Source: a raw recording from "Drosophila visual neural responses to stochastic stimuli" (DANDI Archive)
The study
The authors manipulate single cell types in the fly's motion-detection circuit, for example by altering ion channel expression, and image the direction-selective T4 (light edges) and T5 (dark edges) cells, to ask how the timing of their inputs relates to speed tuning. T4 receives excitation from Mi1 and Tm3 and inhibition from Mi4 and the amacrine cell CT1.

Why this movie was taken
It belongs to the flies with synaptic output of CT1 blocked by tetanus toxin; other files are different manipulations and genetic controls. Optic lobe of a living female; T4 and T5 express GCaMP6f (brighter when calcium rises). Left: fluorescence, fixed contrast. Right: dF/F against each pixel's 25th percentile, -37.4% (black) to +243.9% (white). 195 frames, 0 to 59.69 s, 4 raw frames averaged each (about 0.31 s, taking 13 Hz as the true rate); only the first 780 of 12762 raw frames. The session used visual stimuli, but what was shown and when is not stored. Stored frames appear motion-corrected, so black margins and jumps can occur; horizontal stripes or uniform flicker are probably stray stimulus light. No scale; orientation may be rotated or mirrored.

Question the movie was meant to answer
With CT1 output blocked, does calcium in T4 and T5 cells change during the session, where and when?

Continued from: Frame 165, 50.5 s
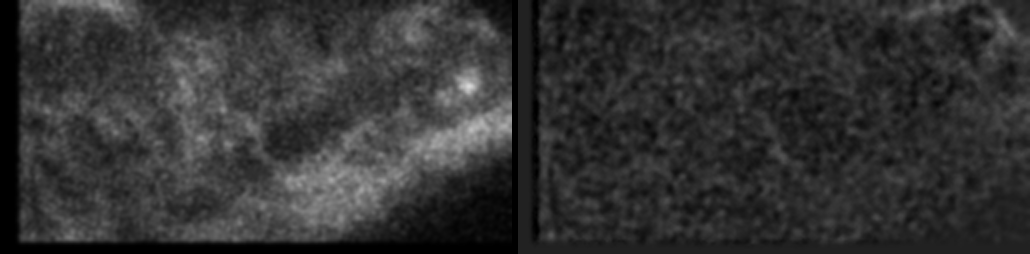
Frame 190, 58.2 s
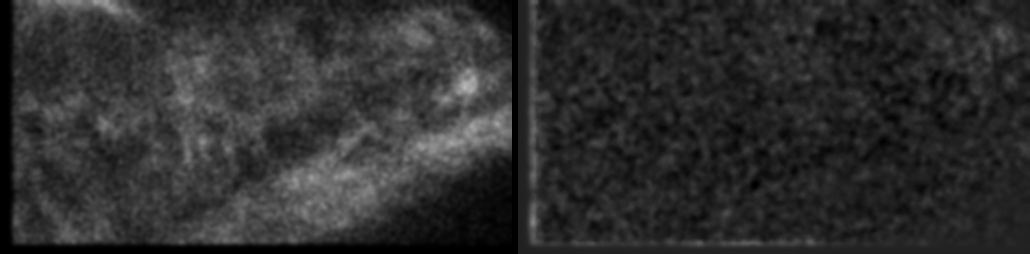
A small group of T4 or T5 neurites in the far meshwork is briefly excited, ending a quieter spell. A compact cluster of spots there appears at 55.7 s, peaks at 56.0 s and is back near baseline by 57.2 s, so its calcium rises and clears within about a second and a half. It brightens in place, in raw fluorescence as well as dF/F, with no matching dark patch, while the vertical column and oblique band stay near baseline. The cluster lies where the inner cluster responded near 23 s, suggesting that similar cells are driven again; the cluster near 31 s lay closer to the field's margin. The drive is probably visual, although no stimulus record confirms it.

The arc also rises weakly, most at 54.5 s, by about 30% and more at its branch on the field's margin. The field hardly moves, and the branches involved resemble those of the 26 s response, so weak calcium is likely. A one-frame brightening of the arc and much of the band at 56.6 s is broader and more likely a focus change.

By 58.2 s T4 and T5 are at baseline. With CT1 blocked, activity again stays local and clears, but without a control its size cannot be attributed to the block.

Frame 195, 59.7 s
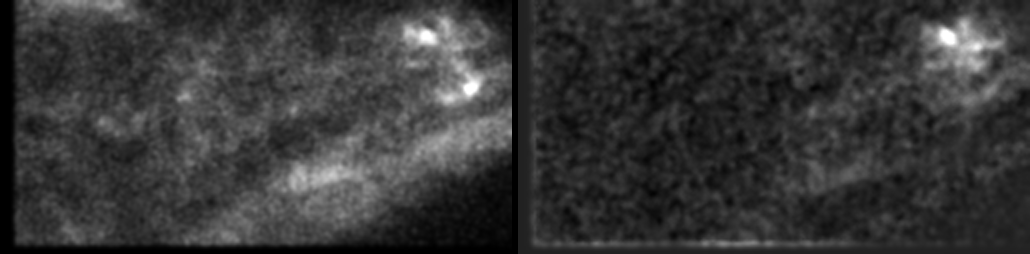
T4 or T5 neurites in the arc around the brightest spot begin a new calcium response, still rising as the movie ends. Weak patches appear at 58.5 s in the part of the arc farther from the oblique band and grow steadily, to about 50% above baseline at 59.4 s. By 59.7 s the arc is about 80% up, and one spot there is intense in raw fluorescence and dF/F, with branches around it. The slow start and late jump suggest weak drive growing stronger. The branches resemble those of the 35 s response, and the same short streak within the oblique band brightens with them, which favours calcium over focus. The field hardly moves and no dark patch matches the main gain.

The arc again follows the far meshwork, here by more than three seconds, as it did by about three to four seconds after the responses near 13, 23 and 31 s. That recurring order makes repeated visual drive more plausible, though the intervals are irregular, stimulus times are missing and the arc also rose weakly before the last meshwork response.

Overall, with CT1 blocked, T4 and T5 show local, mostly brief responses separated by rest. Without a control matched in stimulus and imaging plane, no effect of the block can be identified.

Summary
T4 and T5 turn local differences in light timing into direction-selective calcium signals. From other work, their dendrites combine excitation with inhibition on the null side, where T4 receives Mi4, C3 and CT1 and T5 receives CT1 [PMC7069908]; here CT1's release is blocked. After a broad brightening in the first two seconds, small neurite groups responded separately. The vertical column rose at 8.6 s and again to a peak at 11.1–11.4 s, partly confounded by movement, and an oblique row from the far meshwork into the column followed at 12.9 s. The arc around the brightest spot peaked at 16.6 s, the far meshwork at 23.4 s, and the arc again from 25.8 s for about four seconds. From 30.8 to 32.6 s activity passed from the far meshwork through the column to a chain of spots towards the arc. An oblique row beside the dark lane flared at 34.2 s, and the arc peaked at 35.1 s together with a streak in the oblique band. After about eight seconds of rest, weak responses came in the column at 45.8 s and beside the lane at 48.3 s, then the far meshwork at 56.0 s and the arc from 58.5 s. Probably visual excitation drove successive retinotopic or directional groups, which cleared their calcium once it ended.

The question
The movie answers partly. Calcium does change in T4 or T5, locally and transiently. The clearest evidence is the far meshwork at 23.4, 30.8 and 56.0 s, the column at 31.4–32.0 s, the oblique row at 34.2 s, and the arc at 16.6, 26.5, 35.1 and 59.7 s; raw fluorescence and dF/F rise together there without matching dark patches. The frames from 37.5 to 44.9 s show return to rest. Changes at 0.3, 17.8 and 49.8 s are mostly displacement or focus. T4 cannot be separated from T5, and stimulus times are not stored. A driver-only control fly (Tm3) from the same dataset also shows local, brief responses that move from place to place, so such responses alone are not a sign of the block. Imaging plane and brightness differ between flies, so the movie cannot show what blocking CT1 changed. A raised resting calcium would also be hidden.

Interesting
1. The far meshwork led the arc by about three to four seconds in four episodes, near 13, 23, 31 and 56 s. This could be a stimulus crossing retinotopic space, or successive directions exciting different layers. In four other recordings of this dataset stray light follows one shared schedule, rising near 8–12 and 32–36 s and falling near 22–26 and 46–50 s. If it applied here, the rest after 37 s fell in a steady phase; no such light is visible in this movie. I am moderately confident of the order and unsure of its cause. Mapping receptive fields and preferred directions with timed edges would separate these.

2. The arc responded in at least two forms. Near 26 s it stayed up for about four seconds, brightest at its margin branch and without the band streak; near 35 and 59.7 s other spots dominated and the streak joined in, and the 35 s response lasted about 1.5 s. Different directions, edge polarities or cell subtypes may have been driven, or inhibition without CT1 may limit duration unreliably. The difference in pattern is fairly clear, its cause very uncertain. Repeated identical stimuli in blocked and control flies would test it.

3. Several responses came with tissue displacement, near 9–11, 16 and 34 s. They persist when sideways shift is allowed for, but depth movement could still mimic calcium, or behaviour could raise visual gain; in other work, octopamine, which mimics active states, alters T4/T5 and their inputs [PMC8371135]. My confidence is low. Imaging a calcium-insensitive red marker while filming the legs, in darkness and during stimuli, would distinguish them.

